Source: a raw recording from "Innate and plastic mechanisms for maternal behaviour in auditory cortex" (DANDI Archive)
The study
Virgin female mice can learn to retrieve isolated pups while co-housed with a mother and litter. The authors image calcium in excitatory or inhibitory neurons of the auditory cortex while playing pure tones, pup calls and altered calls, and ask how much of the sensitivity to calls is innate and how experience and oxytocin shape it.

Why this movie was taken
It is one of many recordings made at baseline and at stages around first retrieval, to compare sound responses over co-housing. This virgin (C57BL/6), tested for retrieval every 12 h, was imaged 24 h before she first retrieved. Pure tones in half-octave steps were played; sound times are not stored. One grey panel shows in vivo two-photon imaging of a calcium indicator (type not stated) in inhibitory neurons; a cell brightens as calcium rises with firing. The clip is an excerpt, raw frames 902-1135 of 1450, 232 frames over 59.14 s (about 0.26 s apart), not chosen for its content. It is a 3-frame running mean (0.8 s), lightly smoothed, with fixed contrast and gamma 0.85, enlarged 1.5-fold, with no motion or bleaching correction. Scale is not recorded; the picture may be rotated or mirrored.

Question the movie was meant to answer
Do inhibitory neurons change in brightness during a period of tone playback, and if so which cells, when and for how long?

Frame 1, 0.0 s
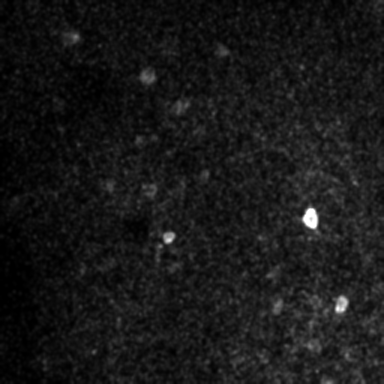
Inhibitory interneurons of the auditory cortex release GABA onto pyramidal cells and onto each other, shaping how strongly, how selectively and for how long the circuit answers a sound. In work on mouse auditory cortex, tones reach these cells through thalamic and local excitatory input; spikes open voltage-gated calcium channels, and the indicator brightens within a fraction of a second, then fades over roughly a second or more as calcium is cleared. This experiment probes which interneurons respond to pure tones in a virgin female a day before she first retrieves pups, giving a baseline for changes with experience and oxytocin.

Only about a dozen somata stand out from dim neuropil, as expected when the indicator is confined to a sparse inhibitory population. One soma far outshines the rest, with a slightly darker centre that probably marks a nucleus with little indicator. A second, below it in the close-up, and a small one across the field are moderately bright; the others are faint, some ring-like. The brightest cell may be firing, but high indicator expression, persistently raised calcium or better focus could look the same in one frame. Only a rise or fall over time can separate these, and without stored sound times a change cannot be tied to a particular tone.

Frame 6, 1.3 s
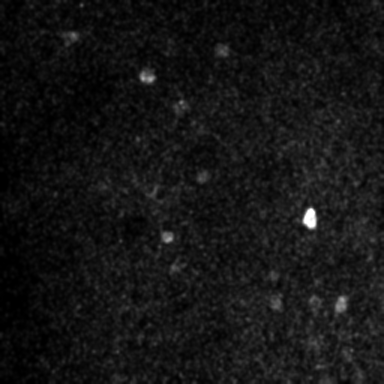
Calcium is probably falling in some interneurons while the tissue also shifts slightly in depth, so this second's brightness changes mix the two. The moderately bright lower interneuron holds for about 0.5 s and then loses some 40% of its brightness at nearly constant size, and the small one across the field loses about a third; clearance after spiking could take this long. One distant soma does the opposite, brightening by about half within the first 0.8 s, so the field does not simply lose focus as a whole.

Outlines change too, which calcium alone would not do. The brightest interneuron briefly loses its dark centre and narrows, as if the optical section moved from its nucleus toward the cap of the soma. A faint soma emerges between the two lower cells, others near the edge of the field fade, and a ring-like cell loses its outline. Breathing or movement of the awake or lightly restrained brain could do this. The brightest soma remains at the display ceiling, so modest changes in its calcium would be hidden.

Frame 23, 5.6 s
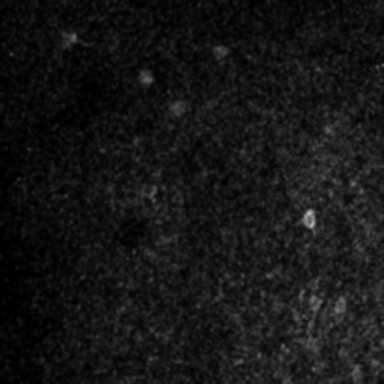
Several interneurons are probably clearing calcium together after a bout of firing. The brightest soma drops below the display ceiling over about 2 to 3 s, then dims to a thin ring by 5.6 s, near a third of its starting signal. The lower right cell, the small interneuron across the field and the distant soma that had brightened fall alongside it, with most of their loss before 3 s. The left neighbour of the lower right cell and the broad, dim distant soma hold steady, and the brightest cell's rim stays sharp around a dark nucleus, so simple defocus explains the loss poorly. A decline over 4 s is slow for one brief burst; firing that tapers off, or a slow indicator, would fit better. I would soften the earlier cap reading: saturation from higher calcium could have hidden the nucleus at 1.3 s.

Tissue movement still contributes. A faint neighbour of the small interneuron vanishes, and by 5.6 s thin processes, probably dendrites, appear below the lower pair and at the base of the brightest soma. No cell shows a clear new calcium rise.

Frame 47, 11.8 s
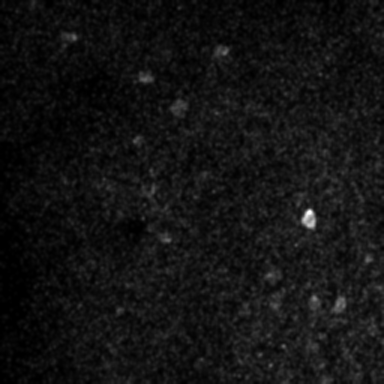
The lower right interneuron gives the best candidate so far for a calcium transient: it roughly doubles between 9.7 and 10.8 s, from faint to clearly bright, then falls partway back by 11.8 s. That fits a brief burst of spikes followed by clearance. It is not alone. The brightest soma recovers from a thin ring to a thick, bright rim, peaks at about 11.3 s and is already dimming at 11.8 s, and small somata to the left of the lower pair and near the field edge rise and peak with it. Shared excitatory input could recruit such a group.

Movement in depth remains a rival. The left neighbour of the lower right cell also brightens and sharpens, and the processes below the lower pair disappear, while the four faint cells farther away roughly hold. The brightest soma dimmed as those processes appeared and brightened as they vanished, so movement may explain part of both phases.

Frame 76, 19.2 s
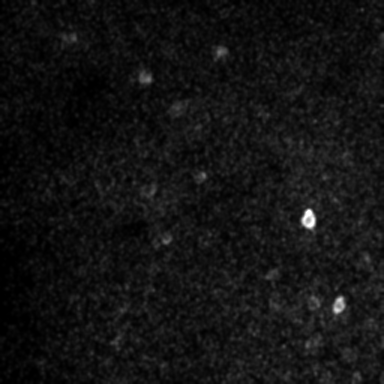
The brightest interneuron and the lower right one probably fire together here: between 17.9 and 19.2 s both brighten abruptly, the first reaching the display ceiling and the second becoming several times brighter than its surroundings. Before that, the brightest soma had dimmed until about 14 s and then held roughly level, while the lower right cell faded and began a slight recovery at 17.9 s. Both keep a dark nucleus inside a bright rim, as expected if calcium rises around a nucleus with little indicator.

The left neighbour of the lower right cell stays a faint ring, so this is not a field-wide brightening. A small mid-field soma also emerges, and two distant cells brighten modestly while another weakens. Shared excitatory input, from a tone or a change in arousal, could recruit such a subset. Movement in depth remains a rival, because the lower right soma also becomes sharper and the same pair was bright at the start. A decay with steady outlines would favour calcium.

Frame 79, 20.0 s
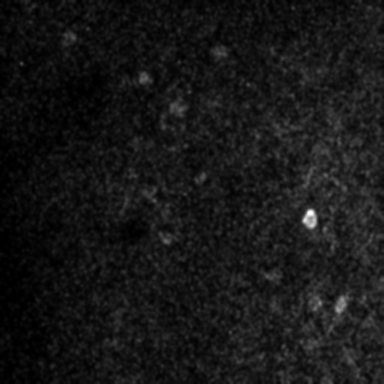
Calcium is probably falling in the brightest and lower right interneurons after their joint rise, while the tissue also moves slightly in depth. Over 0.8 s the lower right soma loses about 40% of its brightness and the brightest cell about a quarter, and the mid-field soma and two distant cells that rose with them dim in step. The lower right soma keeps nearly the same size and oval outline, and its left neighbour remains a ring. This comes close to the decay with steady outlines that would favour calcium, so joint firing at 19.2 s remains a reasonable reading.

The plane still changes. Both somata shift slightly the same way, thin processes, probably dendrites or axons, emerge above the brightest cell and below the lower right one, and the neuropil around the lower pair grows about 30% brighter and more textured. The left neighbour and one distant cell brighten slightly, as expected if the section cuts each soma at a new level. Active neuropil could add to the background, but it cannot be separated from movement here, and the running mean may also have spread a sudden shift across these frames.

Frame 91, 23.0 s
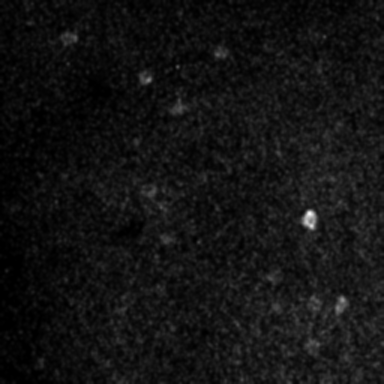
The brightest interneuron probably fired again here, together with one distant cell and the small one across the field, while the lower right one did not join. The brightest soma's rim thickens toward the display ceiling, peaks at about 22 s, then falls over the next second to about its 20.0 s level, with nearly the same outline throughout. The distant cell doubles, peaks within about 0.3 s of it and falls back with it, and the small interneuron follows a similar course. The lower right cell instead fades after 21 s and loses its clear rim. Shared input to a subset could explain this.

Movement in depth remains a strong rival. A mid-field soma appears as a crisp ring at 21.5 to 22.5 s and blurs away by 23 s, and processes below the lower pair come and go around 22 s. However, these processes coincide with the brightest cell's peak, whereas earlier they appeared as it dimmed; the simple link I drew at 11.8 s therefore weakens.

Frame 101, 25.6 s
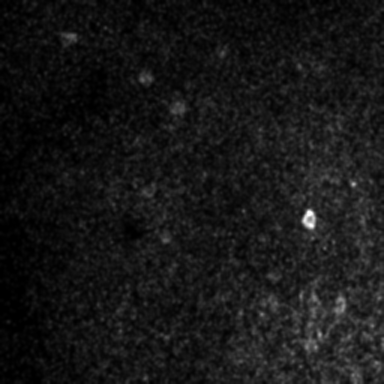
The fine processes around the lower pair probably either became more active or moved into focus here, in a change confined to one corner of the field. From about 24.8 s the neuropil there brightens and grows coarser, most strongly at 25.6 s, while the opposite side stays dark. Calcium entering dendrites and axons together could do this, but movement in depth is at least as likely: the lower right soma changes from a tilted wedge to an upright ring by 24.8 to 25.1 s, then loses some brightness, and its left neighbour breaks up into patchy strands. A similar neuropil change accompanied the shift at 20.0 s.

The brightest interneuron regains a near-ceiling rim by 23.6 s and holds it for 2 s, with its nucleus visible. Sustained firing could maintain this, though its dip at 23.0 s was short enough to be a focus change, which weakens my brief-burst reading. Two of the distant somata fade slightly, so no shared calcium rise reaches the whole population.

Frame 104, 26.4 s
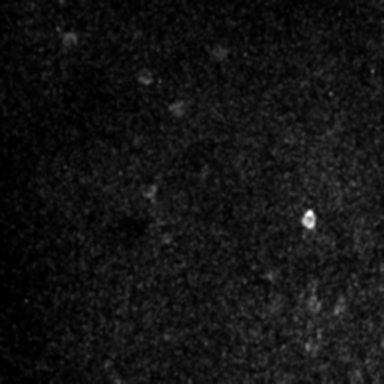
The focal plane has most likely moved back toward its earlier level, ending the brightening of the fine processes around the lower pair. That neuropil fades steadily over 0.8 s to a dim, smoother background. At the same time the lower right soma turns from an upright ring back into a weak, tilted wedge, much as it looked before 24.8 s. This return of shape along with brightness favours movement over a wave of dendritic and axonal calcium. Clearance from active processes could take about as long, though, and the running mean could stretch a sudden shift over this interval.

Other cells also change outline: the left neighbour gathers into a more compact patch, one distant soma broadens as another becomes an arch, and a small mid-field cell sharpens. The brightest interneuron stays near the display ceiling, though its lower rim dims slightly and its nucleus looks less distinct. Its calcium may remain raised, but no cell shows a clear new transient.

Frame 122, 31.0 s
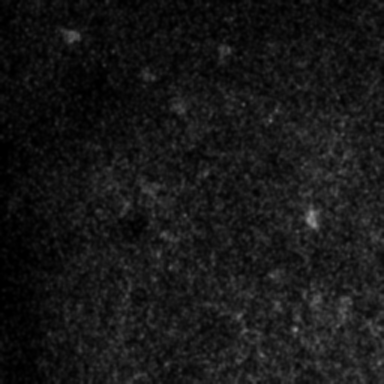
The tissue most likely moves far enough in depth after 29.4 s that the focal plane leaves the middle of the brightest interneuron. By 31.0 s its nucleus-containing ring has become a narrow, spiky patch, slightly displaced, while the lower pair dissolve into diffuse texture and fine processes, probably dendrites or axons, appear to their left. Because this soma is now well below the display ceiling, saturation cannot be hiding its nucleus, so a section through the cap, my first reading at 1.3 s, becomes more plausible again.

Before that shift, the lower right interneuron may have fired briefly: it brightens by 27.9 s, stays up at 28.7 s and then weakens, while its left neighbour remains a faint ring. Its outline also sharpens, so this is only a modest candidate. The brightest soma drops by 27.1 s, partly recovers by 28.7 s and dims again with its ring still visible; calcium may contribute there, but not demonstrably to the later collapse.

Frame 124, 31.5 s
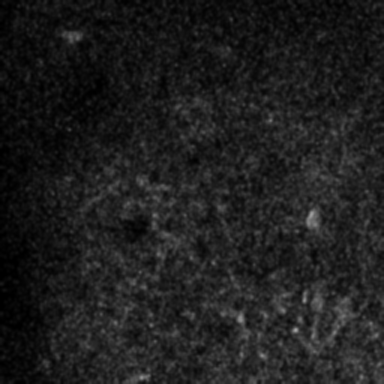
The tissue is probably still moving in depth, carrying the focal plane out of several somata and into a layer of fine processes. Over half a second three of the distant interneurons fade almost into the background, while thin processes sharpen below the lower pair. One runs obliquely from the right cell to meet another in a V, and a third descends from its left neighbour; these are probably dendrites, though their connection to either soma is not certain. Calcium entering dendrites could brighten them, but would not by itself erase the distant somata.

The brightest interneuron changes from a spiky patch to a smooth, slightly dimmer oval without a clear nucleus, consistent with a section still near its cap. Neuropil across the middle and lower field also brightens steadily, leaving a dark gap, probably a blood vessel, more distinct. Diffuse activity in axons and dendrites could add to this, but no soma shows a convincing calcium transient.

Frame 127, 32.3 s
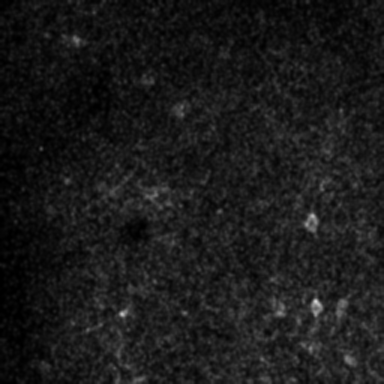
The focal plane has most likely left the layer of fine processes for a level that cuts through somata, though not its earlier one. The brightest interneuron regains a dark nucleus inside a rim by 32.0 to 32.3 s, replacing its smooth cap-like oval, yet it stays as dim as before. Over the same 0.8 s the V-shaped processes fade, two distant somata re-emerge and a small soma appears below the lower pair. The neuropil dims but remains above its level before the movement, and the somata stay displaced sideways by a fraction of their width. The return of the nucleus supports the cap reading at 31.0 and 31.5 s.

The left neighbour of the lower right cell changes most, more than doubling in brightness from a faint smudge to a crisp diamond with a slightly darker centre. It now outshines the lower right cell, reversing their earlier ranking, so it may have fired. But its outline sharpens as it brightens, and this plane may simply cut it nearer the middle. A fade while it stays sharp would favour calcium.

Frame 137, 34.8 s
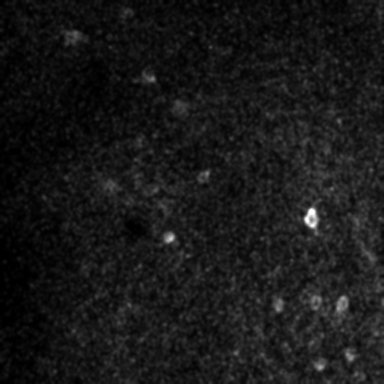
The brain most likely springs back toward its earlier position between 33.8 and 34.8 s, and a group of interneurons begins to brighten as it settles. Most of the sideways displacement has reversed by 34.6 s. The small interneuron beside the probable vessel changes most: almost invisible until about 34 s, it is several times brighter by 34.8 s, more than at any time since the opening seconds. The brightest cell turns from a dim, blurred patch into a sharp rim around a dark nucleus at the display ceiling, the lower right cell becomes a crisp ring, and somata emerge mid-field, to the left of the pair and below it. Refocusing must contribute, since a fibre emerges near the field edge and the oblique processes at the far side have faded. But when the brightest cell and a mid-field soma emerged at 19.2 s the small interneuron did not, so a recurring plane alone explains this poorly and firing probably adds.

The left neighbour brightens until about 32.8 s, blurs as it fades, then returns as a faint but clear ring. Its earlier brightness may have come from a cap rich in cytoplasm, although calcium clearance remains possible; the sharp-outline decay that would favour it was not seen.

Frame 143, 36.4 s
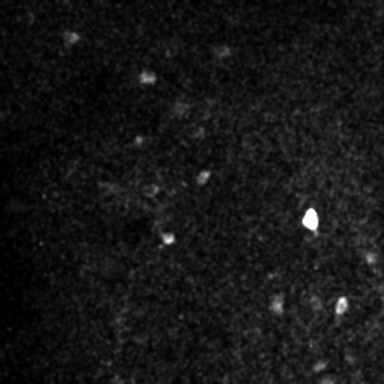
A broad group of inhibitory neurons probably fires together here, the strongest shared rise so far. About ten somata brighten in all, over a second or more, which is slower than one sudden jump in focus. The small interneuron beside the probable vessel and two somata below the lower pair peak at about 35.3 s, at roughly five to ten times their resting signal, and the mid-field soma at 35.6 s. The lower right cell rises mainly from 35.3 to 35.8 s, keeping a dark nucleus inside its rim, and one distant soma climbs until about 36 s. The small interneuron is already falling by 36.4 s. The brightest interneuron loses its nucleus in a saturated soma by 35.3 s and stays at the display ceiling, at full width and with the process at its base, unlike the narrow, dimmer patch at 31.0 s.

The brain displacement just before suggests the animal moved, so movement or arousal is a plausible drive. In other work, running raises interneuron activity in visual cortex [PMC5030095] and, on average, spontaneous firing in auditory cortex [PMC8058405]. A tone remains possible.

The plane still shifts: the left neighbour's ring almost fades and the fibre near the field edge becomes a compact patch. But that neighbour and the broad distant soma stay near their resting brightness, so refocusing alone fits the group rise poorly.

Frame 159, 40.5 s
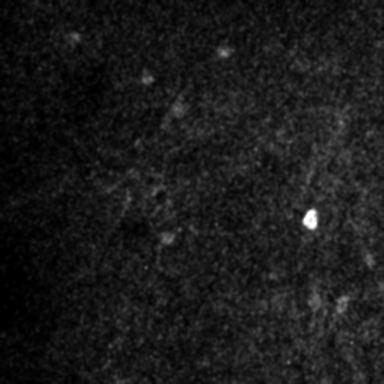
The shared rise unwinds at a different pace in each interneuron, as calcium clearance in individual cells would, while the brightest one stays high for over 4 s. The mid-field soma and those below the lower pair fall halfway within about 1 to 1.3 s of their peaks, the small cell beside the probable vessel in just under 2 s, and the soma to the left of the pair follows after 37 s. The field-edge soma peaks only at about 37 s, and one distant soma rises slowly from 36.4 s, more than doubling by 39.9 s. Slow drift in depth could add to these changes, but hardly explains all of them at once.

The brightest soma remains saturated from 35.3 s through 39.7 s, which suggests continued firing, or slow clearance after a strong bout. Its saturated area shrinks by about a quarter after 37 s, so calcium was probably already falling behind the ceiling. By 40.5 s a small dark nucleus reappears inside a still-bright rim. The tissue most likely moves in depth then as well: fine processes emerge above this cell and neuropil grows coarser around the lower pair. The lower right interneuron holds its rim until about 38.4 s, then fades and becomes a ragged patch by 40.5 s, so its final loss mixes calcium with focus.

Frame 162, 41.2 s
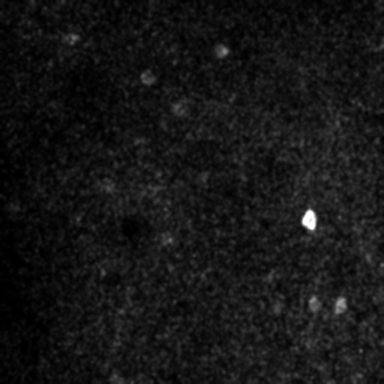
The tissue has most likely moved back in depth, from the layer of fine processes to a level that cuts through somata. Over 0.8 s the process above the brightest interneuron fades and the neuropil around it dims and smooths. Meanwhile the ragged lower pair become compact, clearly bounded somata, a faint soma emerges to their left, and one distant patch rounds into a ring as the soma beside the probable vessel fades. The left neighbour brightens only a little here, far less than when it became a diamond at 32.3 s with the tissue displaced sideways, so the two planes are probably not the same and that episode stays unexplained.

The brightest interneuron keeps a saturated rim throughout, while its nucleus is clearest at 41.0 s and partly fills in by 41.2 s. Its calcium probably remains high, since at 31.0 s a shift toward the processes took it well below the ceiling, though this shift may have been smaller. No other cell shows a convincing transient separate from the refocusing.

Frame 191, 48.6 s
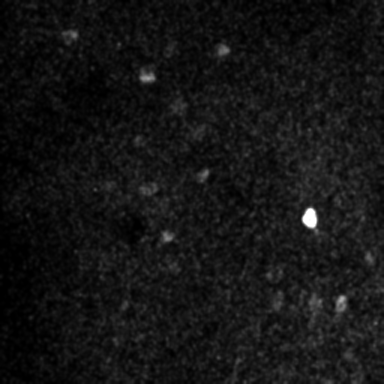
The brightest interneuron probably ends its long high-calcium period, then fires strongly again with several others, although movement accompanies both phases. Its soma falls from the display ceiling at 42.5 s to a dim ring by 43.8 s, still with a clear nucleus, which allows for calcium clearance. The lower right cell and the distant soma that had risen slowly fall over the same seconds. However, small mid-field somata vanish and coarse processes emerge below the lower pair, and by 45.1 s all three somata there are blurred, so the depth of the trough is mostly uninterpretable.

The recovery is more informative. By 46.1 s this cell is again a sharp, nearly full-width ring, yet well below its 42.5 s brightness; it then reaches the ceiling within about 0.5 s and loses its nucleus in a saturated soma by 47.9 s. A distant soma rises with it and nearly doubles again between 47.1 and 48.1 s, to its brightest so far, and the small cell beside the probable vessel and a mid-field soma also brighten severalfold. The left neighbour and the broad distant soma change far less, so shared firing fits better than refocusing alone. The tissue is displaced slightly sideways at this time, so movement or arousal may be linked to the drive.

The lower right interneuron brightens mainly after 47.6 s, again later than the brightest cell.

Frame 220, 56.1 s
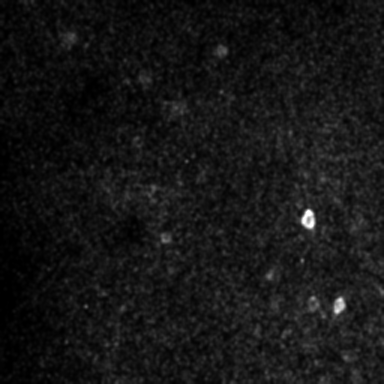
The brightest interneuron probably clears calcium as its firing wanes, then fires again. Its nucleus reappears by 49.9 s, but the rim stays near the display ceiling until 52.2 s, dims sharply by 53.5 s and fades a little more by 54.8 s. The soma keeps nearly its full width and a visible nucleus as it falls, and the left neighbour of the lower right cell stays a faint ring. This is closer than before to a decay with steady outlines, so calcium is more plausible here than at 43.8 s, although mid-field somata fade and the outlines still change slightly. Two distant somata and the one near the field edge also decline over these seconds.

Between 55.3 and 56.1 s the brightest cell regains its saturated rim, and the lower right one goes from barely visible to its brightest in this interval. The brightest cell leads: it has made most of its rise by 55.8 s, when the lower right one has barely begun, a lag of about 0.3 s that is close to the sampling limit. The small cell beside the probable vessel rises with them while their neighbour changes little, so shared excitation of this subset is possible. But the lower right cell also sharpens and small somata emerge, so refocusing remains a rival.

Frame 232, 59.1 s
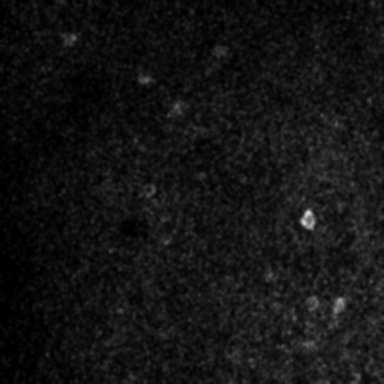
The lower right interneuron most likely fires a strong burst here, giving the clearest calcium transient in this excerpt. Between 56.1 and 56.6 s its soma jumps to the display ceiling and its nucleus is lost in the signal. It is still very bright at 57.1 s, then fades over about 1.5 s, as expected when spiking stops and calcium is cleared. Its outline changes little until 58.1 s and its left neighbour stays a faint ring, so refocusing explains this peak poorly; I gave the rival of refocusing too much weight for this cell at 56.1 s.

The brightest interneuron peaks slightly earlier, at 56.1 to 56.3 s, and is already dimming while the lower right cell is at the ceiling; its soma stays nearly full width, and it brightens a little again at about 58 s. A distant soma and the ring near the field edge rise last, at about 56.8 s, much more weakly. Several interneurons thus rise within a second but in sequence, so any common input did not drive them in step.

Movement in depth continues, and by 58.6 s the lower right soma blurs, so its final dimming mixes clearance with focus. Without sound times, the burst cannot be assigned to a tone.

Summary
Inhibitory interneurons of the auditory cortex release GABA onto pyramidal cells and one another. In other work, tones excite them through thalamic and local inputs, and calcium entering with their spikes brightens the indicator. Here about ten of the visible somata changed brightness, often together.

The largest event was a shared rise at 34.6 to 37 s, just after the brain had been displaced sideways and in depth for about 3 s. Most cells fell halfway within 1 to 2 s, but the brightest interneuron stayed saturated until about 39.7 s. Weaker shared rises came near 11.3, 19, 22 and 48 s. The lower right interneuron gave the clearest single transient, peaking at 56.6 s and fading over about 1.5 s.

Throughout, the brain moved in depth. Around 20.0, 31.0 and 40.5 s fine processes appeared as somata changed outline, and at 31.0 s even the brightest cell became a narrow, dim patch. Many changes therefore mix calcium with focus.

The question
The movie answers this partly. Some inhibitory neurons do change in brightness, and firing is a likely cause in several. The lower right cell is the firmest case: it rises between 56.1 and 56.6 s, while its left neighbour stays faint, and fades by about 58.5 s. The brightest cell probably has raised calcium for over 4 s from 35.3 s, and again from about 46.6 to 52.2 s, though saturation hides its peaks. The small cell beside the probable vessel and a mid-field soma probably rise at about 35 s, to six or seven times their resting signal, for 1 to 2 s at half height. The left neighbour and the broad distant soma did not join. Depth movement still contributes, and without sound times no change can be called a tone response.

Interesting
1. Many interneurons brighten together right after a large displacement. The animal may have moved, and movement or arousal may have recruited them: running raises interneuron activity in visual cortex [PMC5030095] and, on average, spontaneous firing in auditory cortex [PMC8058405]. In another recording of this same field, with only slow drift, most of the same cells again varied together while the left neighbour and the broad distant soma did not follow. I am moderately sure calcium rose, but not why. Pupil and running records with logged tones would test this.

2. The two most active interneurons often rise within a fraction of a second of each other (19.2, 56.1 to 56.6 s), yet the brightest holds its signal for seconds while the lower right one fires more briefly, and at 22 s the lower right one does not join. They may share input but differ in subtype or excitability. Confidence is low. Cell-attached recording, then subtype staining, would separate these.

3. Movement in depth can itself create false links between activity and running [PMC7318612]. Brightness in several cells here follows the sideways position of the tissue, so part of the shared signal may be focus. An inert second fluorophore and multi-plane imaging would test it, and show whether sounds themselves trigger movement that could mimic responses.

